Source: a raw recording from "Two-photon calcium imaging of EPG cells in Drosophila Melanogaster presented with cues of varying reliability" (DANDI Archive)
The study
The authors image EPG neurons, the head-direction (compass) cells of the Drosophila central complex, in head-fixed flies walking on an air-supported ball with a visual stripe and/or wind as direction cues. They ask how cue reliability shapes the head-direction signal and how cues are combined and learned.

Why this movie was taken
It is one of many recordings and was not chosen for what it shows. An adult female (fly 63, 60D05/GCaMP7f) sees a bright stripe rotating in open loop, independent of her turns; its speed, direction and position are not in the file. GCaMP7f brightens with calcium, a proxy for activity. The protocerebral bridge runs across the frame; each half maps the full circle of directions. Top: fluorescence, mean of 12 planes. Bottom: rise above each pixel's 20th percentile in the clip, more smoothed; leftover brain movement also shows there. 138 frames, 0 to 29.88 s, about 0.22 s apart, each averaging two volumes. Motion was corrected in-plane only, bleaching not corrected; contrast is fixed; the view is rotated and may be mirrored; scale unknown. Ball heading, recorded to 27 s, is nearly constant from about 4 to 10 s, and changes before and after.

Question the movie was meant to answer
Where along the bridge is EPG calcium raised, and how does this change over time while the stripe rotates and the fly stands or turns?

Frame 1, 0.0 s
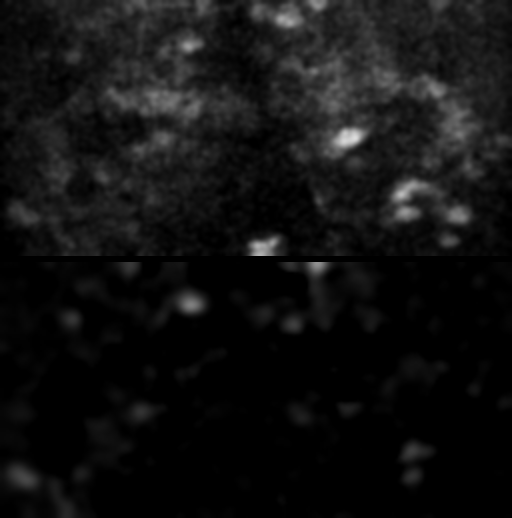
EPG neurons carry the fly's compass. Each receives input in one wedge of the ellipsoid body, a ring-shaped neuropil, and sends an axon to one glomerulus of the protocerebral bridge. In other recordings, local excitation and broad inhibition keep one bump of activity on the ring, which appears in the bridge as two matched peaks, one per half. Self-motion signals push the bump around as the fly turns, while visual ring neurons, through plastic inhibitory synapses, tie it to landmarks. Here the stripe rotates regardless of her turns, so the two inputs can disagree; the calcium peaks should show whether the compass follows the stripe, her turning, or neither cleanly.

At the start, GCaMP7f outlines the bridge only faintly, as a diffuse band in one half and a patchy arch in the other, and no matched pair of peaks stands out. The rise over baseline is weak along both halves. It is stronger in compact spots, including one above the left band and one at the far lower left. Such spots, many lying off the band, are probably EPG cell bodies or neurites, although residual brain movement could make them flicker. The heading signal is therefore weak or unresolved at this moment, and one frame cannot show which.

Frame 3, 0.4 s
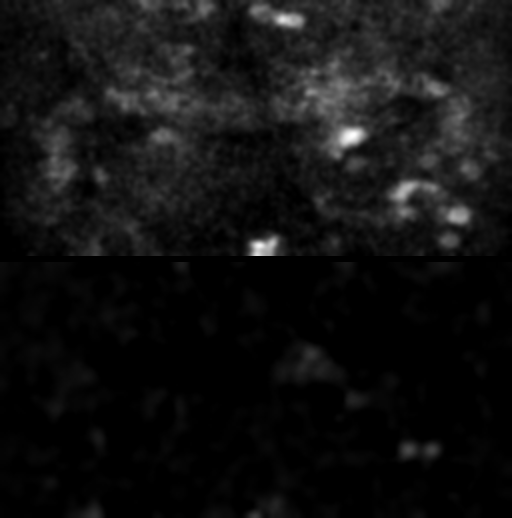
The EPG population may be starting to show a weak heading signal: by 0.4 s, GCaMP7f has risen slightly in the medial glomeruli of the right half, near the midline, a rise not evident at 0.2 s. In the bridge, the same direction is represented medially in one half and laterally in the other, so its partner should lie in the outer left arm. That arm shows only a trace of rise, too faint to call a matched peak. One frame cannot separate a forming bump from noise, and nothing yet says whether stripe or self-motion would be driving it.

The scattered spots in the first frame now look more like brain movement than calcium activity. Several separated spots vanished together by 0.2 s, while the outer left arm became clearer, as expected if the tissue shifted in depth. Some may still be cell bodies, but their brightening should not be read as firing.

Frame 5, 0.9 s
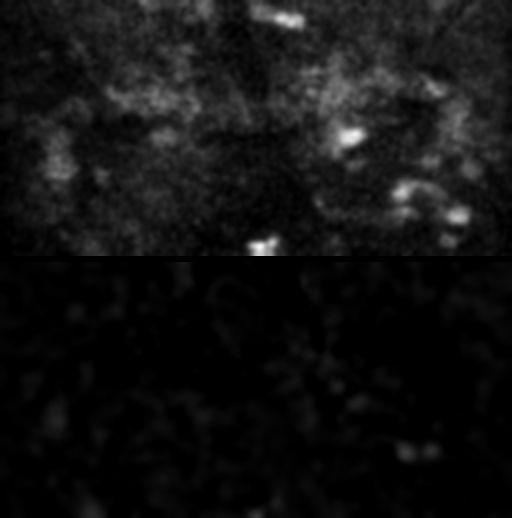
The EPG population briefly shows what may be a matched pair of peaks, then loses most of it. At 0.7 s, GCaMP7f is still raised in the medial glomeruli of the right half, reaching slightly closer to the midline. The outer left arm now rises too, roughly where the partner of a medial right peak should lie. That makes a weak heading bump more plausible than it was at 0.4 s. By 0.9 s the medial rise has broken up into background flicker, and only a faint trace remains in the left arm.

The right side rises about one frame ahead, but both sides are highest at 0.7 s and fall to about half by 0.9 s, as two copies of one bump should. Both stay near noise level, so a bump is not established. A real one may have weakened as input to the ring changed, but a small depth shift could also contribute: the bright body below the right band changes shape at 0.7 s and largely recovers by 0.9 s. The paired spots that persist farther out lie on a curved process off the bridge, and are not heading peaks. No movement along the bridge can be read yet.

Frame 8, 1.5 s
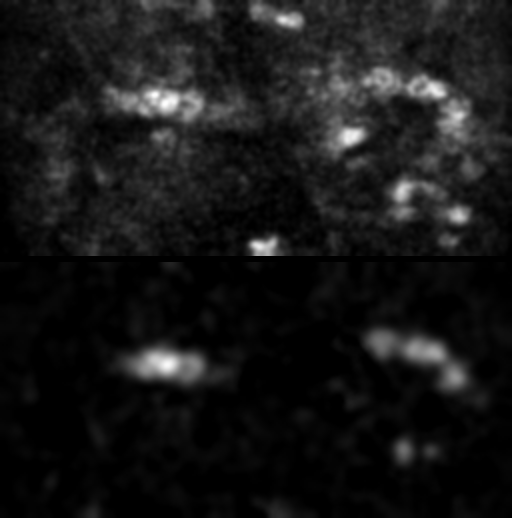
The EPG population now forms a clear heading bump, seen in the bridge as a peak in each half. GCaMP7f rises faintly in the middle of the left band at 1.1 s, and by 1.3 s several middle-to-outer glomeruli of the right arch have joined it. Both peaks strengthen together to 1.5 s, the left more strongly. Their positions fit one direction represented twice. The bright bodies off the bridge stay nearly constant, so a depth shift is unlikely to explain the rise.

The bump grows mostly in place over about 0.4 s; no peak slides in from the outer left arm or medial right glomeruli. Those regions dim slightly as it strengthens, as expected if broad inhibition suppresses competing directions, though this is a guess. The faint pair considered at 0.7 s therefore did not visibly become this bump. Stronger visual drive or movement-related input could have raised the activity; neither can be identified here.

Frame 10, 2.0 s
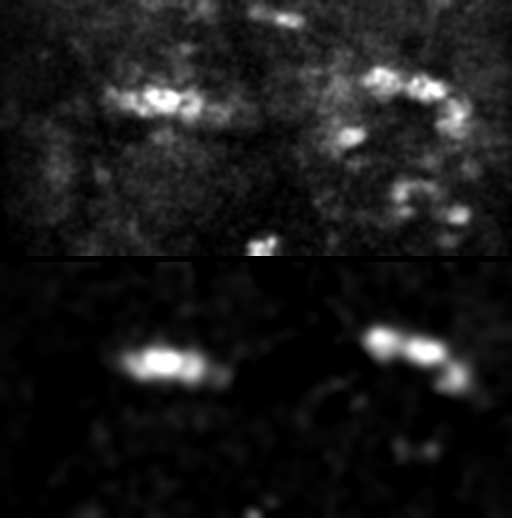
The EPG bump keeps strengthening while its position on the compass stays nearly fixed. GCaMP7f rises again in both halves at 1.7 s. By 2.0 s it has risen further in the right arch, least in its outermost active glomeruli, while the left peak brightens over most of its length, with its core now at the display limit. Bodies off the bridge hold steady or dim slightly, so the gain is probably calcium, not depth.

A turn of the represented heading should carry both peaks the same way along the bridge. Instead, the centre of each peak stays put from 1.5 to 2.0 s while its signal grows by about half or more, so growth in place fits better than rotation over this half second. The climb since 1.1 s outlasts the sensor's own rise time, suggesting sustained or increasing firing, probably supported by recurrent excitation. Whether the stripe or walking supplies the drive remains unknown.

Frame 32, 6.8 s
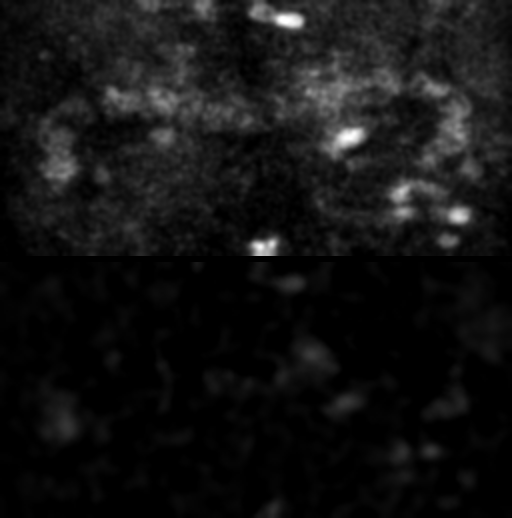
The EPG compass moves its bump between nearly opposite directions about once every 1.9 s, and the bump weakens after about 4 s. From 2.4 to 2.8 s GCaMP7f rises in the outer left arm and medial right glomeruli, a matched pair. The mid-left and mid-to-outer right pair returns by 3.5 to 3.9 s, as strong as at 2.0 s. The first pair is back from 4.4 to 4.8 s, the second from 5.2 to 5.9 s at about half its earlier strength, and the first again at 6.3 s, almost faded by 6.8 s.

The changeovers near 2.3, 3.1 and 4.1 s are too quick to give a direction. Around 4.8 to 5.0 s, though, the medial right peak edges toward the midline while the midline end of the left band and the outer end of the right arch brighten, as expected when each copy runs off one end of its half and re-enters at the other. From 6.1 to 6.8 s both peaks again drift the same way, toward the midline on the right and down the arm on the left. A rotating heading, with its fast crossings blurred, fits this better than two sites trading activity in place.

Ball heading is nearly constant after about 4 s, so turning is an unlikely cause and the rotating stripe a likely one. In other flies bump amplitude rises with rotational speed (PMC9729112), which may explain the dimming. The recurring pair makes the tentative 0.7 s bump more credible.

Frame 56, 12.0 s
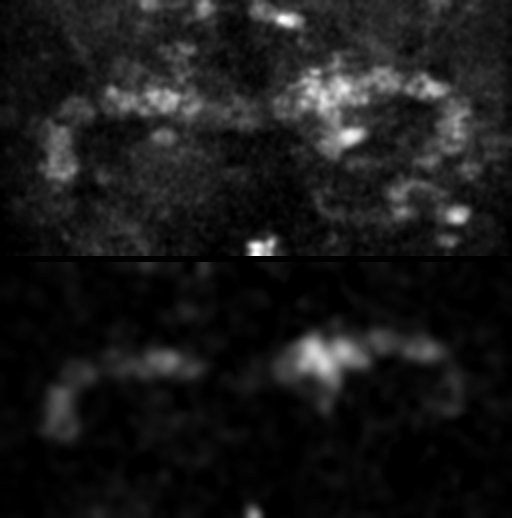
The EPG bump nearly dies away, keeping its beat, then recovers and for a moment runs backward. The mid-left and mid-to-outer right pair is faint at 7.4 to 7.6 s and fainter at 9.4 to 9.6 s, with the other pair barely visible between them at 8.3 s. At 10.0 s almost no rise remains. By 10.5 s GCaMP7f has risen in the medial right glomeruli and outer left arm. From 10.7 to 11.1 s activity spreads outward along the right arch and from the outer arm into the left band, and the mid-left and mid-to-outer right pair dominates from 11.3 to 11.8 s. By 12.0 s the first pair leads again, and the other persists weakly, perhaps partly as slow sensor decay.

Both halves shift together, opposite to the drift of 4.8 to 6.8 s, and then both reverse, as one heading signal should. The outward shift passes through the glomeruli in between over about three frames, so it looks like travel rather than a jump, and the outermost right glomeruli stay comparatively weak. The return takes only a frame or two and could be a fast sweep blurred by averaging.

The recovery begins around when ball heading changes again, so movement probably raises the gain. Ball heading swings only about 40 degrees and then 56 back between 10 and 12 s, sampled once a second, whereas the bump crosses nearly half the ring. Turning alone therefore seems too small; the bump may have taken the shorter way round toward the stripe, but that is a guess.

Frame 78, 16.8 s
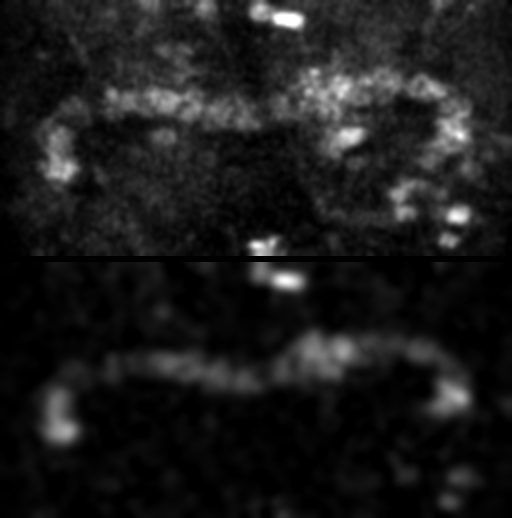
The EPG compass carries its represented heading around the full circle in about 2 s, and does so twice. From 12.2 to 12.6 s GCaMP7f is high in the medial right glomeruli and outer left arm. By 12.9 to 13.1 s activity has run across the midline end of the left band while the outer right end lights up, as expected when peaks wrap around each half, and by 13.5 s the mid-left band and outer right arch carry the bump. The first pair returns at 14.0 to 14.6 s. On the second lap the peaks wrap from 14.8 to 15.0 s, the right peak then extends toward the midline as the left shifts slightly outward by 15.5 s, and the first pair is back at 16.1 s. At 16.6 to 16.8 s another wrap begins.

Both peaks move toward the midline on the right and outward on the left, the direction seen at 4.8 to 6.8 s and opposite to the shift of 10.5 to 11.1 s, which therefore stands out as a brief reversal. The wrap is followed over several frames and so looks like travel. The other crossing, as at 13.7 and 15.7 s, takes about one frame, with the signal spread along both halves; a fast sweep blurred by averaging and sensor decay, or a jump, would look alike.

Ball heading changes by less than 100 degrees while the bump makes two full laps, so turning is far too small to carry it. The rotating stripe is the likelier driver.

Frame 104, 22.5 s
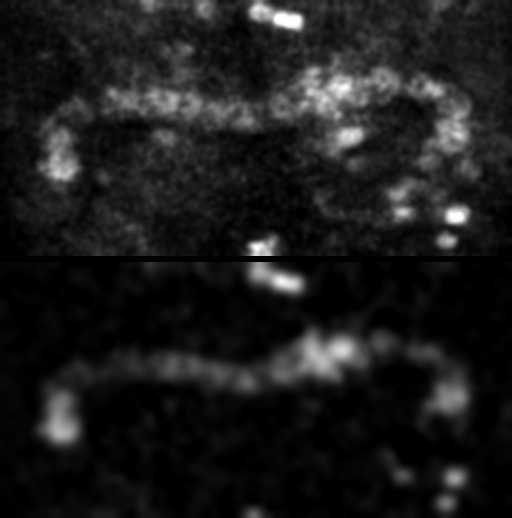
The EPG compass carries its represented heading through about three more circuits, at about 2 s each and in the same direction as near 16 s. The medial right glomeruli and outer left arm lead at 18.3, 20.1 and 22.0 s, and the outer right arch and mid-left band between them, at 17.4, 19.4 and 21.4 s. The last lap is the clearest. From 20.3 to 20.7 s activity runs through the midline end of the left band while the outer end of the right arch takes over. The right peak extends toward the midline by 21.4 s while the left strengthens mid-band. By 22.0 s the first pair is restored, and the left signal then settles toward its outer end. At 22.5 s both halves begin to wrap, restoring a spread pattern like that at 16.8 s.

The stepwise spread favours travel around the ring over alternation between two sites. Travel is uneven: the bump strengthens with little movement from 21.2 to 21.4 s, then crosses quickly by 21.8 s. Recurrence at this steady pace fits the rotating stripe. Ball heading moves back and forth by less than 60 degrees in the once-a-second record, so turning cannot account for three full laps.

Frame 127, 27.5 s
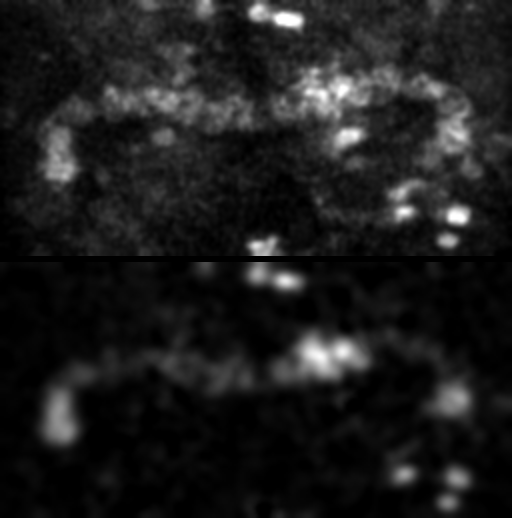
The EPG compass keeps circling in the same direction, completing about two and a half circuits by 27.5 s at the earlier pace and strength. The outer right arch and mid-left band lead near 23.2, 25.1 and 27.0 s, and the medial right glomeruli and outer left arm near 24.0 and 26.0 s. On the last lap GCaMP7f is high in the first of these medial right positions from 25.7 to 26.2 s. Both peaks settle slightly onward, then by 26.6 s wrap to the outer right bend and mid-to-medial left band. The right peak spreads toward the midline through 27.3 s, and the medial right and outer left pair leads again at 27.5 s.

The bump lingers near two roughly opposite directions. It crosses from mid-left to outer left within a frame or two, and passes the wrap more gradually, over about three frames. During crossings the rise spreads along both halves rather than disappearing, as expected of a moving bump blurred by averaging. Uneven landmark input or attractor stability could produce the uneven pace.

Ball heading changes by little more than 120 degrees over these five seconds, against roughly 900 degrees for the bump. I therefore favour the stripe as driver over turning, although stripe position is unavailable for confirmation.

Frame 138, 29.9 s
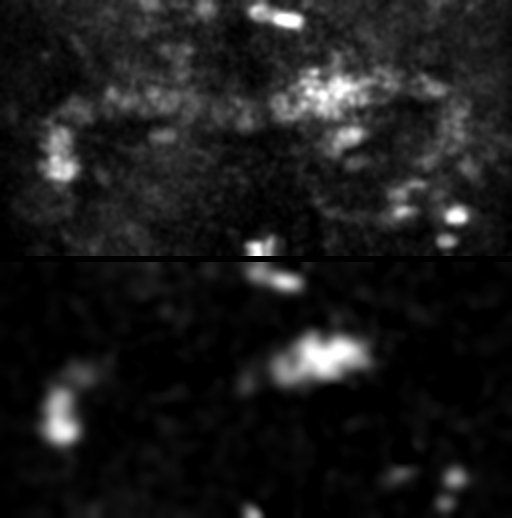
The EPG compass completes another circuit in about 2 s, immediately after the last and in the same direction, ending near where it began. At 27.9 s GCaMP7f is concentrated in the medial right glomeruli and outer left arm. By 28.4 s it is weak and spread along both halves, strongest at the outer right bend and left arm tip, as expected during a wrap. By 28.8 to 29.0 s the outer right arch and mid-left band carry the bump, the left peak edging outward as the right extends toward the midline. After a second spread frame at 29.4 s, the first pair is restored by 29.9 s.

When one pair is strong, the opposite glomeruli fall near baseline, consistent with the broad inhibition proposed earlier. The spread frames are probably rapid crossings blurred by averaging and sensor decay, although a jump remains possible.

This regular return strengthens the case for the rotating stripe as driver, but ball heading was not recorded after 27 s, so turning cannot be excluded here.

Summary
EPG neurons carry the fly's sense of direction as one bump of activity on a ring, copied as a peak in each half of the bridge. Recurrent excitation and inhibition probably sustain it, while visual and self-motion inputs move it. Here the bump returns about every 1.9 s. The medial right glomeruli fire in sixteen pulses, from a faint one near 0.7 s to one still under way at 29.9 s, nearly evenly spaced except around 10.7 s. From about 4.6 s the peaks travel one way around the circle, with one clear exception: from 10.5 to 11.1 s they move the opposite way before turning back. Before 4.6 s the direction is not resolved.

GCaMP7f peaks are clear by 1.5 s and stay strong to about 3.9 s. They then weaken pulse by pulse, almost vanish near 10.0 s, and are strong again by about 11.5 s. Ball heading is nearly constant from about 4 to 10 s, yet the rhythm continues. The rotating stripe thus probably sets the bump's position, and movement or arousal its strength.

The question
Largely answered. EPG calcium rises as matched peaks that move the same way along both halves. The medial right glomeruli pair with the outer left arm (22.0, 26.2 and 29.9 s), and the outer right arch pairs with the mid-left band (1.5, 15.0 and 29.0 s). Peaks move toward the midline on the right and outward on the left, then wrap around. The period is 1.9 to 1.95 s while ball heading is constant and while it changes. The ball turns less than 200 degrees in all, against about nine laps after 12 s alone, so turning cannot carry the bump. In another trial of the same fly the bump circles with the same period in the opposite direction, and in two other flies with a period near 5.7 s, as expected of an imposed stimulus whose speed and direction vary. Lag and offset cannot be measured because stripe position is missing. The wrap is resolved over several frames; the crossing from mid-left to outer left is too fast at 0.22 s per frame.

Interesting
1. Strength and timing separate. During the steady-heading period the peaks fade over several cycles, yet faint pulses stay on beat. The same fly's other trial also begins with a steady ball and a faint bump on the same beat, which strengthens about when the ball starts to turn. In other flies bump amplitude rises with rotational speed (PMC9729112). I am fairly confident of the pattern, less of the cause. Test: compare many bouts against all ball velocities, with the stripe on and off.

2. The bump runs backward once, as it recovers from near silence. A weak bump may take the shorter way to a distant stripe, or self-motion may briefly win; the ball's recorded swing of about 40 degrees is small for the distance covered. Confidence is good for the event, low for the cause. Test: align to stripe position and look for reversals at other walking onsets.

3. The bump lingers near two roughly opposite directions. Uneven visual input, a gap in the display (some arenas leave 90 degrees dark, PMC10881393) or preferred attractor positions could cause this. Confidence is moderate. Test: image faster and vary stripe speed and starting position.

4. After about 12 s the medial right, outer right and outer left pulses exceed those before 5 s, while mid-left pulses only regain their earlier height. Plasticity of visual inputs could do this, but some off-bridge structures dim as others brighten, so depth drift may contribute. One bright body near the midline pulses once per lap and is probably an EPG cell body or neurite. Confidence is low. Test: add a calcium-insensitive marker.

